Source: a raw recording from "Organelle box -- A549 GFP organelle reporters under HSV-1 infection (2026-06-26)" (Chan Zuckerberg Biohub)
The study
Live A549 human lung adenocarcinoma cells, each well carrying one GFP-tagged organelle marker, are left uninfected or given mCherry-tagged herpes simplex virus 1 (HSV-1) at MOI 3 and imaged on a spinning-disk confocal.

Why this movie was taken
It is one of many fields in a systematic collection, not chosen for what it shows. This infected field is from well C4; the marker was filmed in 32 infected fields (wells B4, C4) and 9 uninfected ones (well A4). Four panels show one field: top left, GFP-tagged ACTB (actin cytoskeleton marker), maximum projection that may not span the whole cell depth; top right, label-free phase reconstructed from brightfield, one plane; bottom left, the virus's mCherry, which marks infected cells, one plane; bottom right, Hoechst (DNA), one plane. Seven frames, at 0, 3, 6, 9, 12, 15 and 18 h after virus was added; 0.352 µm per pixel. Cells can move, divide or detach unseen between frames. Fluorescence has gamma 0.7 and fixed contrast; the brightest parts can saturate. Bleaching, drift and focus are uncorrected. Fields of one well may overlap and are not independent replicates.

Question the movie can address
What, if anything, happens to GFP-ACTB, cell shape, nuclei and viral mCherry over 18 h after virus is added, and how does this compare with uninfected fields?

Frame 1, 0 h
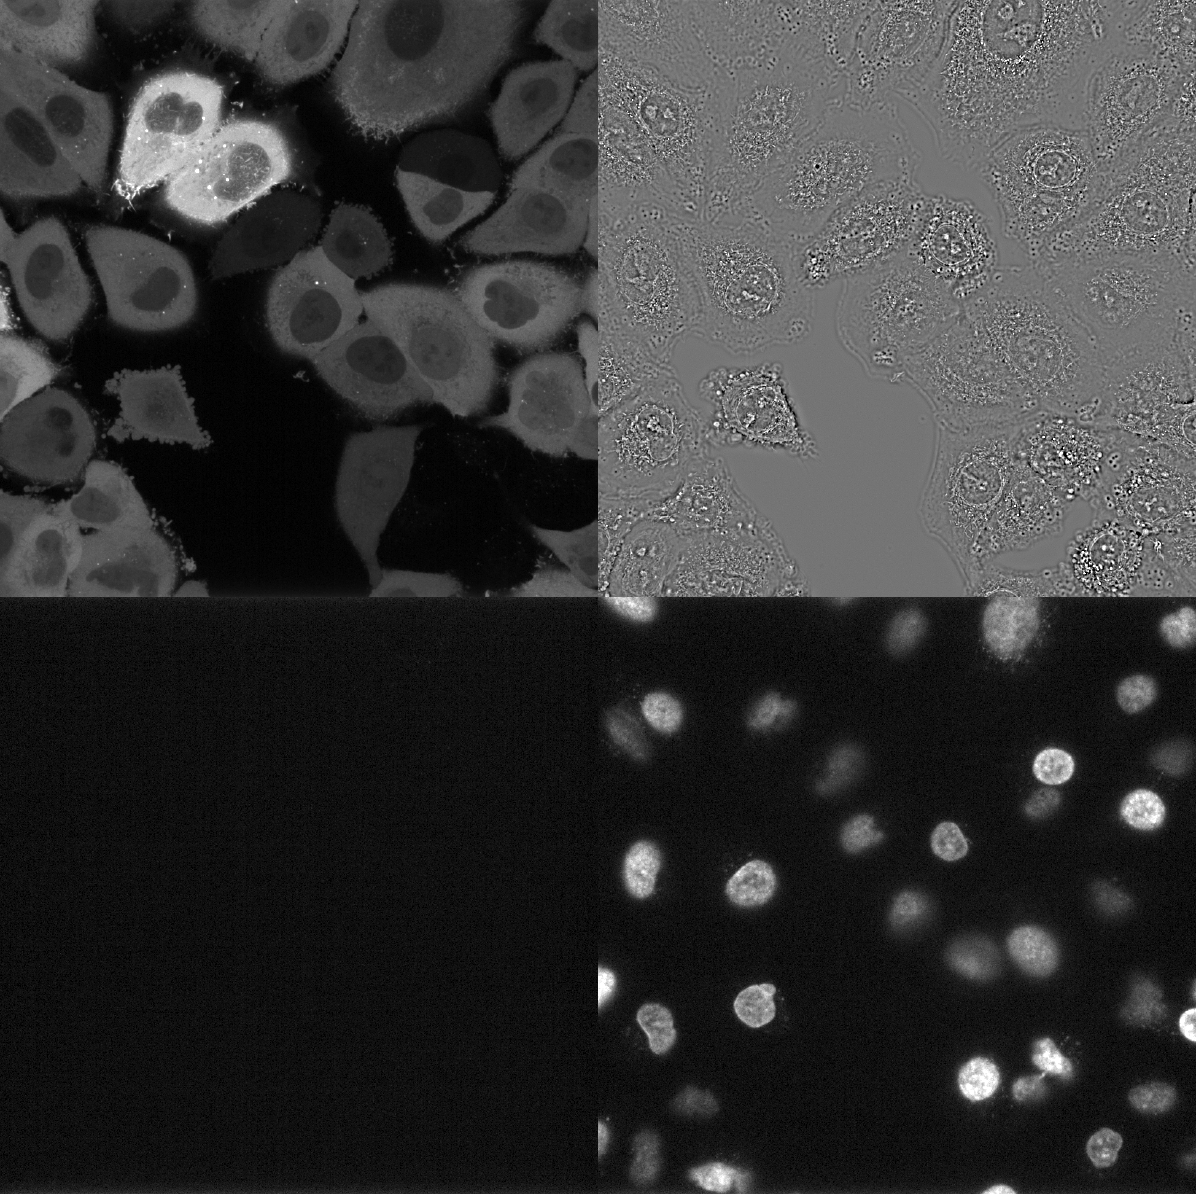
A549 cells are lung epithelial tumour cells that grow as flat, adherent islands, and their shape depends on actin cycling between soluble monomers and filaments in the cortex, protrusions and adhesions. HSV-1 enters, delivers its DNA to the nucleus and takes over transcription and replication there. In other studies it also remodels actin and rounds cells up. This experiment asks whether those changes appear here, using mCherry to show which cells express viral products.

At 0 h the culture is at its pre-expression baseline: no cell has detectable mCherry, as expected before viral genes have been expressed, so infection cannot yet be assigned to any cell. Most cells are spread, with thin margins in phase. GFP-ACTB is mostly diffuse in the cytoplasm and weaker over nuclei, suggesting a large unpolymerised pool, with fine surface projections at some edges and few obvious stress fibres. Expression varies widely: two neighbours are very bright with puncta, probably from high expression, while some cells with Hoechst-stained nuclei toward the lower right have almost no GFP. Nuclei are mainly oval with textured chromatin, though some are lobed. One angular, isolated cell has a knobbly edge and a budded nucleus, so stressed-looking cells already exist and cannot be blamed on viral replication.

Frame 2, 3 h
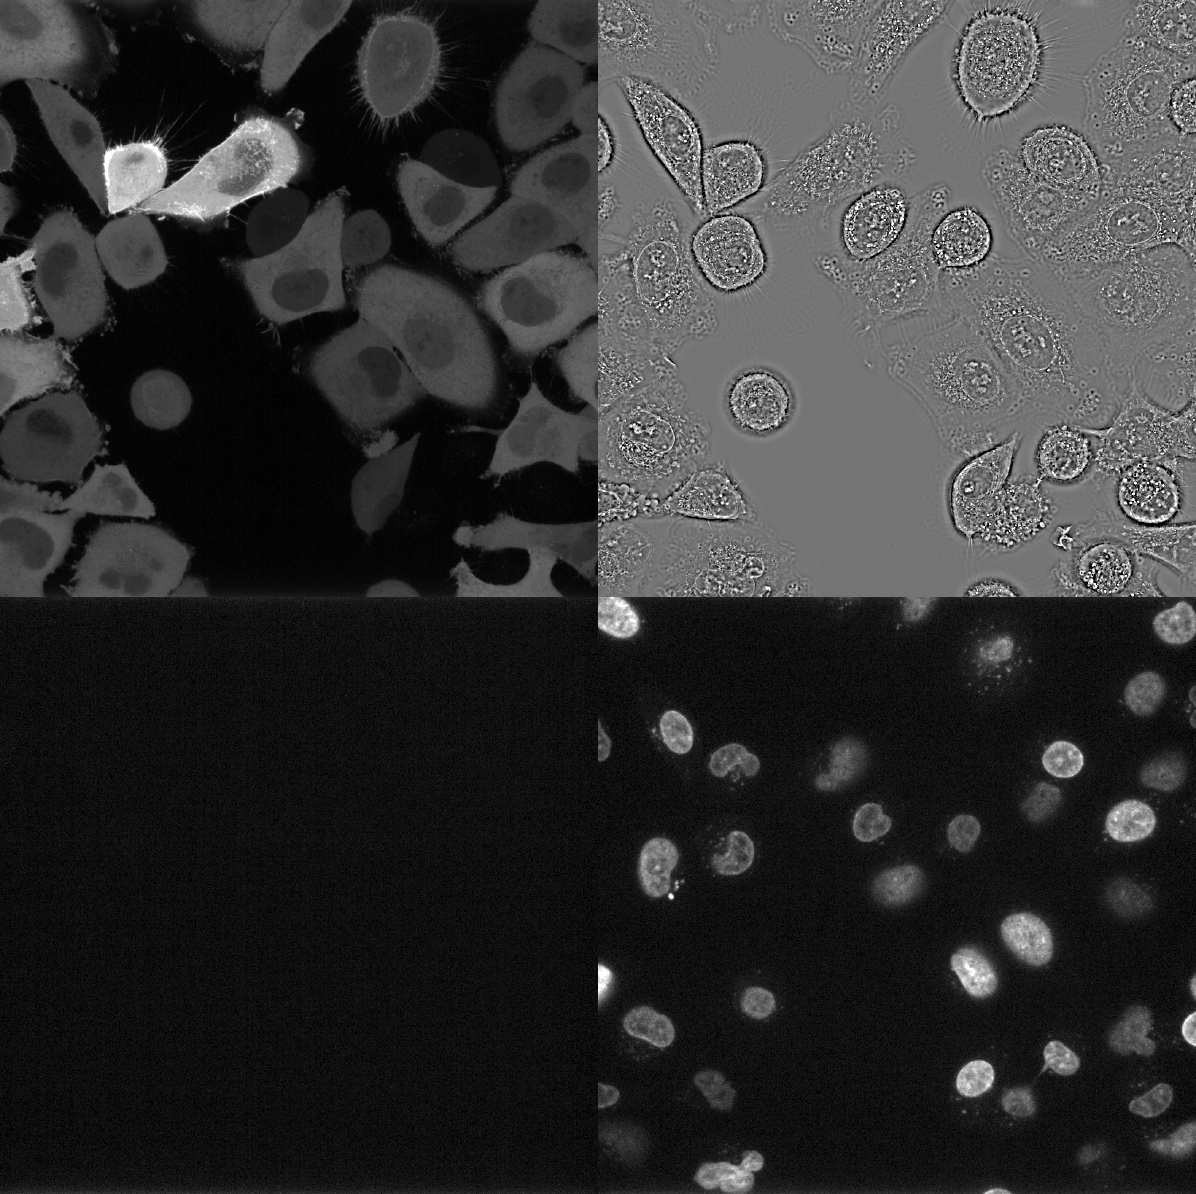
Many cells have pulled in their margins and become compact by 3 h, though mCherry is still undetectable. The large spread cell at the top has shrunk to a thick-rimmed oval ringed by fine GFP-ACTB-containing fibres. These are probably retraction fibres, left attached as actomyosin contraction and weakening adhesions drew the edge inward. The isolated angular cell is now a smooth disc, while several neighbours remain spread. Rounded cells mostly keep interphase-like nuclei, so mitosis does not explain the rounding. Two neighbouring nuclei are joined by a thin Hoechst thread, probably a chromatin bridge from an earlier division.

GFP-ACTB stays largely diffuse in most cells, but the bright pair shows more organised actin: one has a strong cortical rim, and its elongated neighbour has a filamentous mesh over the nucleus.

Cells cover about 72% of the field, down from 84% at 0 h, and two other infected fields also contract. Three uninfected fields instead gain cover over the same interval, so imaging alone is an unlikely cause. Incoming or early HSV-1 products could be loosening adhesion, but an effect of the inoculum itself is not excluded.

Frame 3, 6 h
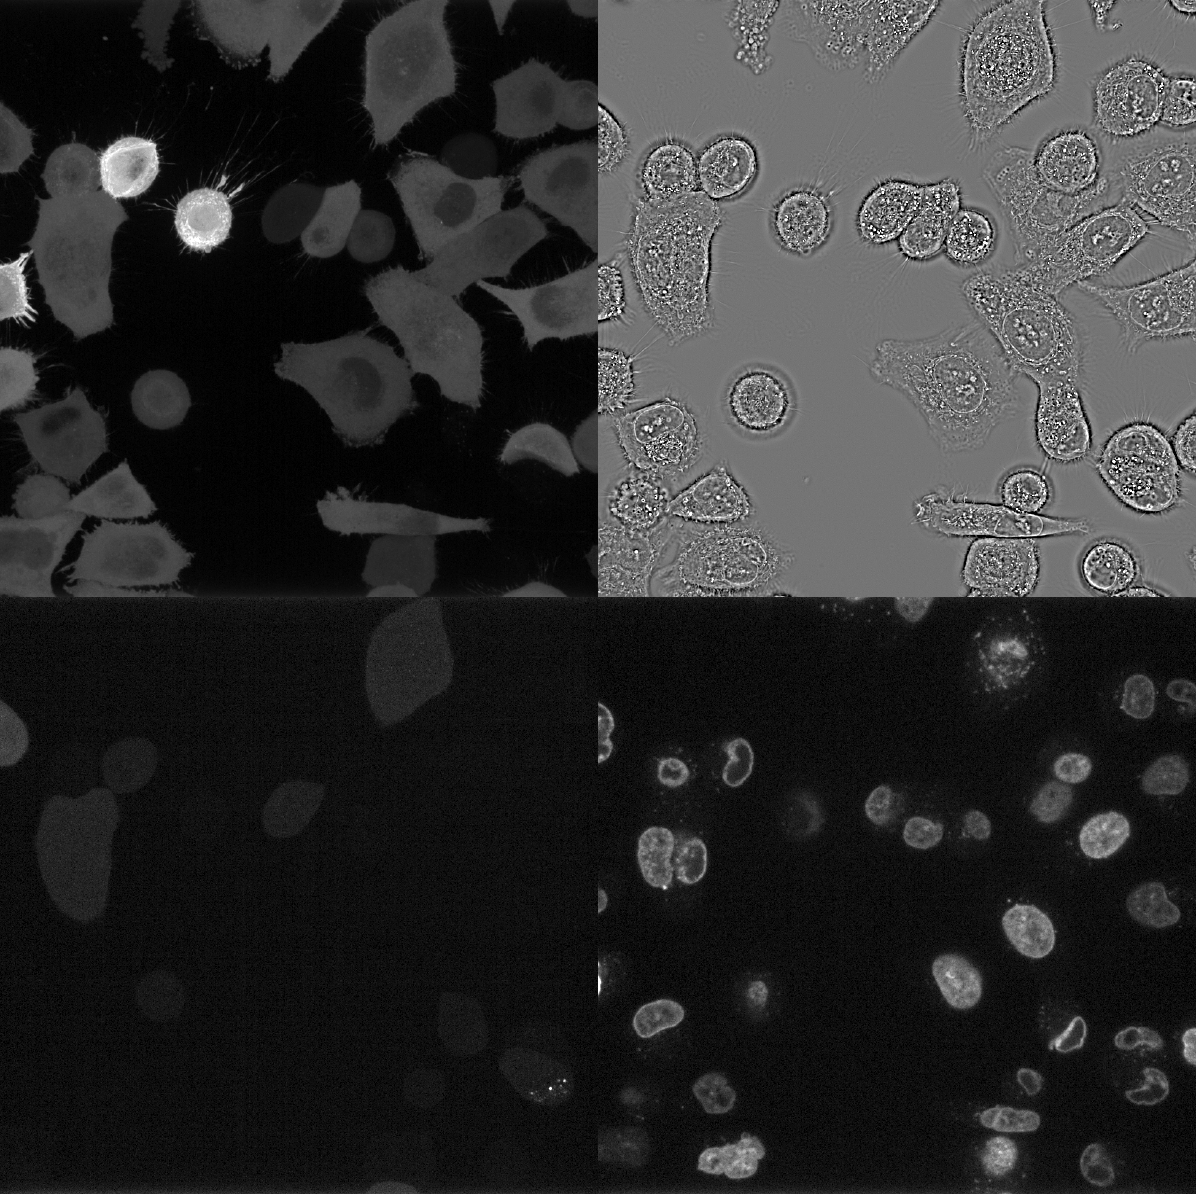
By 6 h the infection has reached detectable viral expression: mCherry appears faintly and unevenly, strongest in a cell at the left edge and absent from many others. It is mostly diffuse, but one compact cell already has bright puncta inside its Hoechst-outlined nucleus, the first sign of nuclear foci. Several mCherry-positive cells have hollow nuclei with Hoechst confined to a thin rim, and a round cell beside the bright pair has a rimmed nucleus while its mCherry is barely above background. Central, well-spread negative cells keep evenly textured chromatin. Expanding viral replication compartments, which displace host chromatin outward in other HSV-1 work [PMC6832731], are the likely cause.

Contraction continues, leaving cells over only about 59% of the field while uninfected fields keep filling. Within the field, though, shape follows mCherry less closely. The bright elongated cell has collapsed into a ball trailing GFP-ACTB retraction fibres although its mCherry is barely above background, while the top cell that contracted by 3 h has begun to respread despite being positive. Rounding is therefore reversible and cannot identify which cells express the reporter. GFP-ACTB remains diffuse in most cells.

A large positive cell on the left now appears to hold two nuclei, one hollow, where two cells lay side by side at 3 h. Virus-driven fusion is possible, but so is overlap.

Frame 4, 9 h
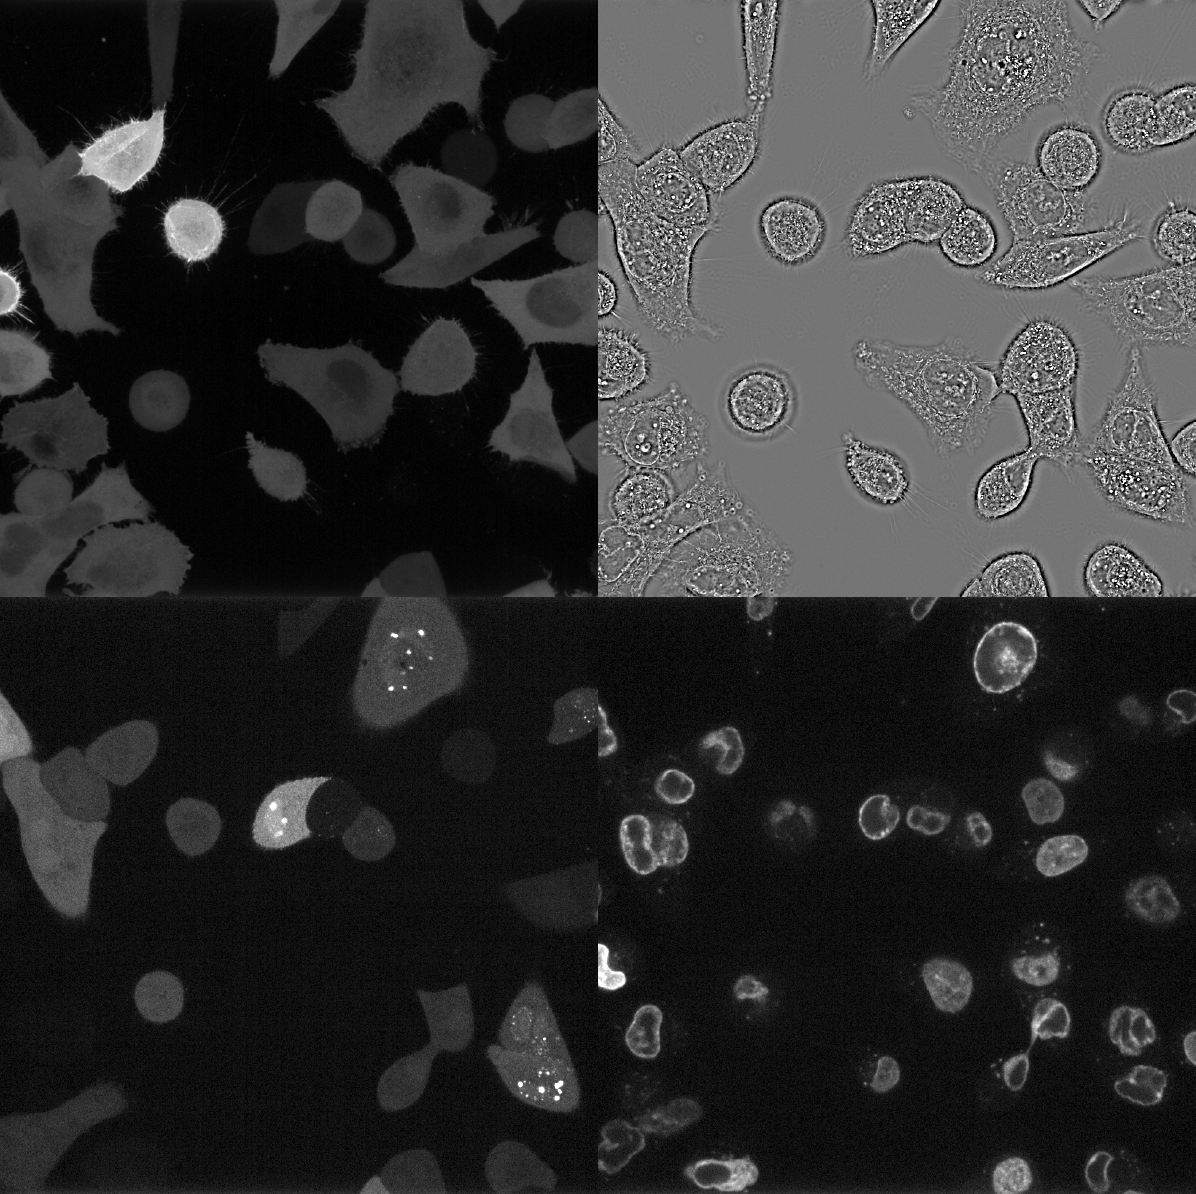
HSV-1 gene expression rises sharply between 6 and 9 h: the field's mCherry above background increases about sevenfold and more cells become positive, though the central spread cell remains negative. Within the central trio expression is staggered, with the left cell bright, the right cell weak and the middle cell only just positive. Bright mCherry foci lie within the Hoechst-defined nuclei of the large top cell, many against its rim, the left trio cell and the lower-right positive cells. The viral product therefore probably accumulates in nuclear replication or assembly sites, but the fusion protein is unspecified.

Host chromatin is reorganising in parallel. The left trio cell's textured nucleus becomes a hollow rim, and the weakly positive middle nucleus is already hollowing. The top cell's enlarged nucleus has a bright rim around a central DNA mass, consistent with expanding viral compartments.

Actin and shape remain poorly tied to infection. One bright GFP-ACTB cell respreads with a cortical rim and thick bundle while positive, yet the central cell's negative neighbour contracts. The two weakly positive cells joined by a narrow bridge are the pair whose nuclei already shared a Hoechst thread at 3 h. A chromatin bridge left from an earlier division is therefore more likely than one stretched nucleus or virus-driven fusion.

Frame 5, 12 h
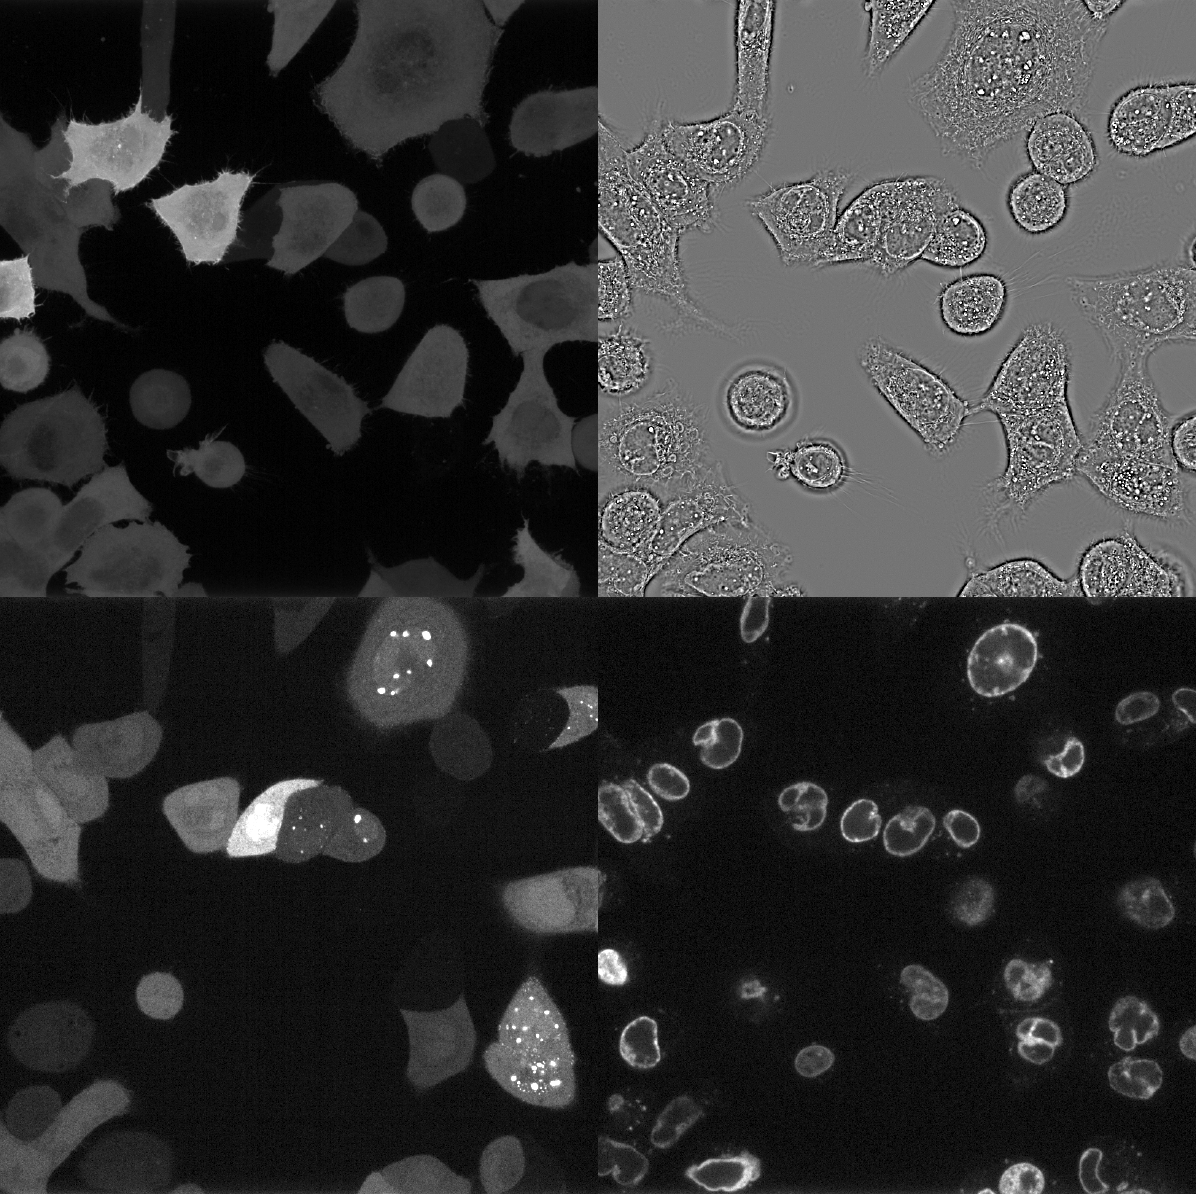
HSV-1 expression spreads and roughly doubles, but cell shape still does not track it. In the central trio, mCherry now fills the nucleus of the left cell to the display limit, the middle cell rises from just detectable to moderate signal with small foci, and the right cell develops clear nuclear foci. This staggered timing could reflect different entry times, viral doses or expression rates. The middle cell's hollow nucleus enlarges, while the top cell's central DNA mass shrinks but persists inside its rim, consistent with expanding viral compartments.

The second bright GFP-ACTB cell respreads while positive, so it can still rebuild adhesions and protrusions. Below the top cell, a polygonal cell with barely any mCherry rounds up beside a neighbour that has been round since 3 h and is faintly positive. The central negative cell narrows to less than half its 9 h area, and the isolated negative cell rounds with a knobbly GFP-ACTB-containing cluster; sub-threshold infection or general stress could explain these.

The bridged pair seen at 9 h now lies within one compact mCherry-positive outline, with two Hoechst-rimmed lobes pressed together. Since their nuclei were already distinct and linked at 3 h, the two sister cells have probably drawn together or merged; a membrane marker would be needed to tell.

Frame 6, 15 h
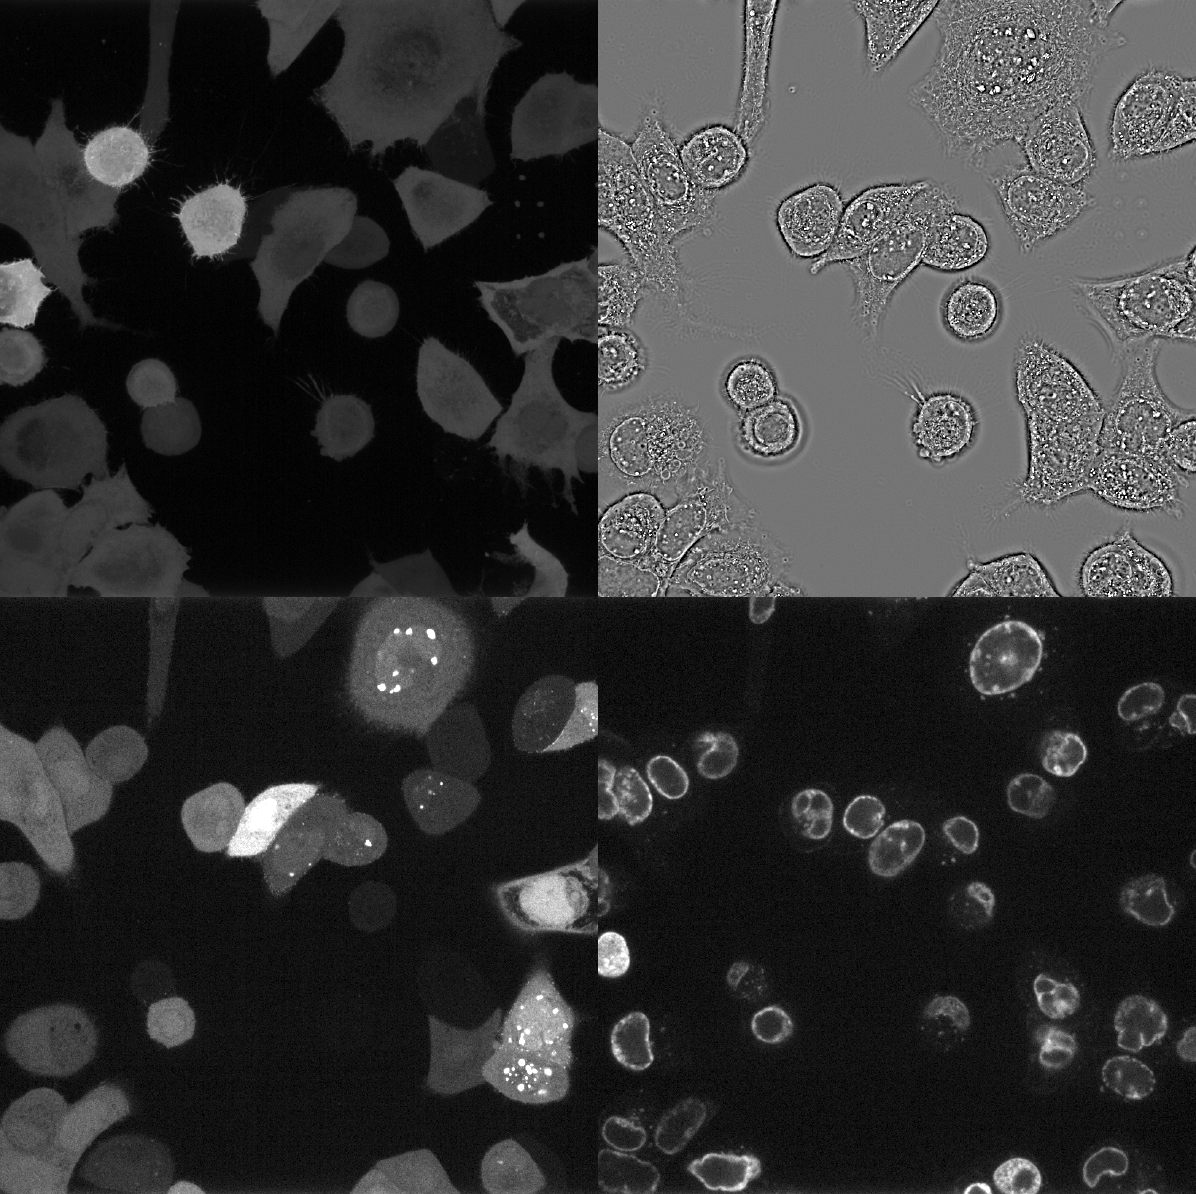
HSV-1 expression keeps advancing, though more slowly across the field, while rounding and respreading continue independently of it. In the cell at the right edge, mCherry roughly doubles in the nucleus. A clear zone lacking both mCherry and GFP-ACTB has opened in the cytoplasm around that nucleus, leaving a thin positive outer rim. This is probably vacuolation or swelling of a perinuclear compartment within one cell, since the same spread cell and nucleus can be followed from 6 h. The left trio cell's nucleus stays at the display limit and its cytoplasm is bright too, so the product occupies both compartments.

Below the top cell, the cell that rounded by 12 h respreads into a polygon just as nuclear mCherry foci appear, which favours sub-threshold infection at 12 h. Both bright GFP-ACTB cells, positive and spread at 12 h, have contracted again and are ringed by retraction fibres. The trio's middle cell instead extends a tapered protrusion. The central cell collapses, leaving GFP-ACTB fibres, with mCherry barely above background and a mottled nucleus. Infected cells therefore retain contractile, reversible actin control. The smooth round disc, strongly positive, now touches a faintly positive round cell with brighter GFP-ACTB. No lysis is evident, and general stress could still drive some rounding.

